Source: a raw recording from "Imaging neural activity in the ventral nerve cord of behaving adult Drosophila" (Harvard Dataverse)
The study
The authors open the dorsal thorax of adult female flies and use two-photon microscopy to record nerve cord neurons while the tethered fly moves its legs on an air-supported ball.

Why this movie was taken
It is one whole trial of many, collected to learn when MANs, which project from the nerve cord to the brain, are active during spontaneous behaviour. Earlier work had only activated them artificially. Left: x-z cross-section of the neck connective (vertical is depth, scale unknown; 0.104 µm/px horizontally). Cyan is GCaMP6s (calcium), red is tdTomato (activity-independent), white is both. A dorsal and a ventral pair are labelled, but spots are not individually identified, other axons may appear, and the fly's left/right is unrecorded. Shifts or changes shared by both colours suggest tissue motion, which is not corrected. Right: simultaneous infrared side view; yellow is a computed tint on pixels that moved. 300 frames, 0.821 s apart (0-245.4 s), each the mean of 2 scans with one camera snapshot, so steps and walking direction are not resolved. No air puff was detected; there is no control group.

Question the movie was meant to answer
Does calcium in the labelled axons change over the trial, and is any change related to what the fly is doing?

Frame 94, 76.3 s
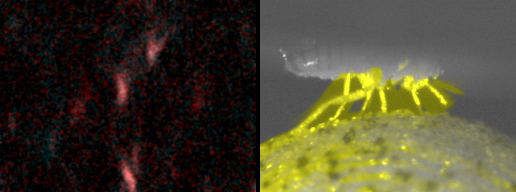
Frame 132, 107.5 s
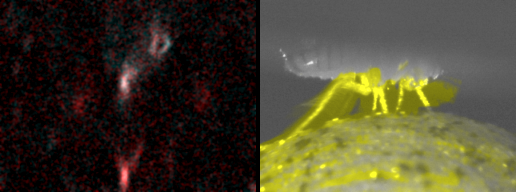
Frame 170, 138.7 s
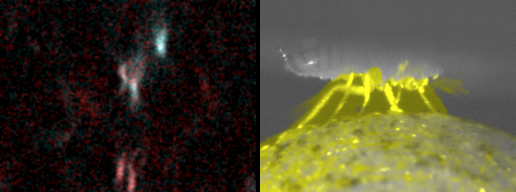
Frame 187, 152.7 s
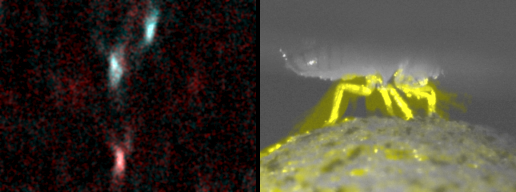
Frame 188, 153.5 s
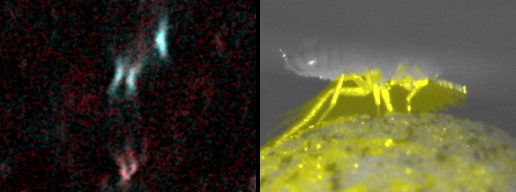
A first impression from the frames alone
Abdominal posture follows MAN calcium during walking better than ball movement does. Seen: in the lulls near 47, 76, 109-114 and 164-173 s the abdomen's surface sits slightly back and down, and it shifts forward as calcium returns. Ball movement is extensive in both high and low periods. Posture does not predict the low calcium of grooming. Inference: the axons may report body pitch, abdominal load or a stance tied to pushing the ball, or posture and firing may both follow the same walking state. A posture change could also shift the connective in the imaging plane, although the persistence of tdTomato argues against that as the whole cause.

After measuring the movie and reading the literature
Walking fly's abdomen shifts with moonwalker neuron calcium
In all four movies checked (three flies), the abdomen of a walking tethered fly shifts slightly forward when calcium is high in neurons that signal from the nerve cord to the brain, but in only one movie does this clearly outdo leg and ball motion, and during grooming the two come apart.

Two limits first. Pushes and signed ball velocity cannot be scored from these snapshots, so the most likely cause is inferred. And the abdomen clearly beats leg and ball motion in only one of four movies.

Moonwalker ascending neurons carry signals from the nerve cord to the brain. In this trial the fly grooms at the start, then walks almost continuously, so ball movement is near ceiling while calcium varies several-fold. The first reader noticed that in calcium lulls the abdomen sits back and down. That is right in 4 of 4 named lulls.

During walking the tdTomato-normalised ratio correlates with forward (0.71) and upward (0.74) abdominal displacement, but not with ball tint (-0.09). The relation survives high-pass filtering, removal of the long lulls, and covariates for connective position, tdTomato and leg and ball tint. Posture predicts held-out blocks with R2 0.75, against 0.17 for an image model of legs and ball. The moving tissue is the posterior abdomen, not the measurable upper thorax or head. The shifts are around one pixel or less.

The forward part repeats in 4 of 4 movies from three flies, at r 0.35-0.74 for the abdominal patch, and the ventral edge's forward shift survives the covariates in all four. The upward part does not repeat: in fly 2 the patch moves down with calcium while its glint moves up. In one fly 2 trial posture alone predicts nothing held out (0.01) and legs and ball do better (0.38); in fly 5 the ranking depends on the comparison model.

The authors found dorsal MANs active when all six legs push the ball, and a later study found prominent pushing encoding. The economical reading is a shared state: bracing or pushing engages the neurons and shifts the abdomen. Calcium rises coincide with abdominal shifts and an excess of ball pauses. Yet the coupling persists away from pauses, and leg and ball images predict the abdomen poorly in most movies. Passive deformation of a glued abdomen is also open.

A pure abdominal-posture code is unlikely: in grooming the walking model predicts 1.39 and the ratio is 0.26, and standing-still relations disagree between movies. Frame spacing of 0.82 s does not settle which comes first.

I found no report relating MAN activity to abdominal movement in the passages read or the searches made; figures, supplements and extended data were not visible. The deciding test is to score pushes and signed ball velocity from the archived full-rate data in all five flies, and ask whether the abdomen still adds prediction.

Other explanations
1. MANs carry abdominal posture, tension or pressure information, or share abdominal motor drive (about 20%). For: forward coupling survives motion covariates in 4 of 4 movies. Against: the abdomen is forward in grooming while calcium is lowest; standing still it is inconsistent: fly2_1818 |r|<=0.26 (55 frames), fly5 patch forward -0.55 (27 frames), fly2_1805 ventral forward +0.46 (35 frames). 
2. Passive mechanics: leg reaction forces deform a body whose head and abdomen are glued to the stage (about 15%). For: upward shift here and in fly5. Against: no comparable signal in the measurable upper thorax or head; fly 2's patch goes down. Not excluded; a looser abdomen would deform more. 
3. Imaging artefact from connective shift or focus (about 3%). Connective position and tdTomato do correlate weakly with the ratio, but partial r is -0.75/+0.69 with both as covariates, and tdTomato vs glint is -0.19/+0.20. The red-dominated lower profile follows less (-0.40/+0.36). 
4. Tint or lighting artefact on the glint (about 2%). Registration and centroid agree; ventral edge and flank texture move; three flies show it.

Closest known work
PMC6197219 (opened), nearest: same neurons and dataset; dMAN activity with six-leg pushdown. Left as new: a frame-by-frame abdominal shift that tracks the ratio during walking; no abdominal measure found there. 
PMC10076225 (opened by keyword): MANs show more prominent encoding of pushing and backward walking, weaker of forward walking; pose estimation included the abdomen. No MAN-abdomen relation in passages read; extended data not seen. 
PMC9411199 (opened by keyword): nerve-cord imaging with implants; no MAN-abdomen result found. 
PMC12222017 (opened by keyword): DNa12 activation evokes abdomen movements; no MAN-abdomen functional link in passages read. 
PMC2944847 (not opened; abstract opening only): periodic ventral abdominal contractions in mosquitoes; a lead on mechanics.

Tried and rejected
Ball horizon height as a pushdown measure: too noisy, r about 0. Ball motion blur as a speed proxy: no relation, noisy; since these proxies are weak, their nulls do not exclude a ball-speed effect. Thorax/head displacement: no clear relation. Pauses as the whole explanation: relation persists away from them. Leg-and-ball image model as the whole explanation: R2 0.17 here, but it beats posture in fly2_1805 (0.38 vs 0.01). tdTomato or connective shift as the whole explanation: rejected by covariates. 'Upward' as a general direction: rejected, fly 2's patch moves down. Order: here lag 0 is best; in both fly 2 movies posture one frame earlier is better (-0.62 vs -0.52; 0.54 vs 0.32), in fly5 lag 0; marker and decay were chosen, so not settled. Size in micrometres: scale unknown. Processing: two-scan means, smoothing and one camera snapshot per frame blur and subsample but would not by themselves align two separately recorded signals; shared slow drift was tested by high-pass and circular shifts. The yellow tint is added to the camera panel; abdominal blocks with more than 3% tinted frames were excluded from the block map.

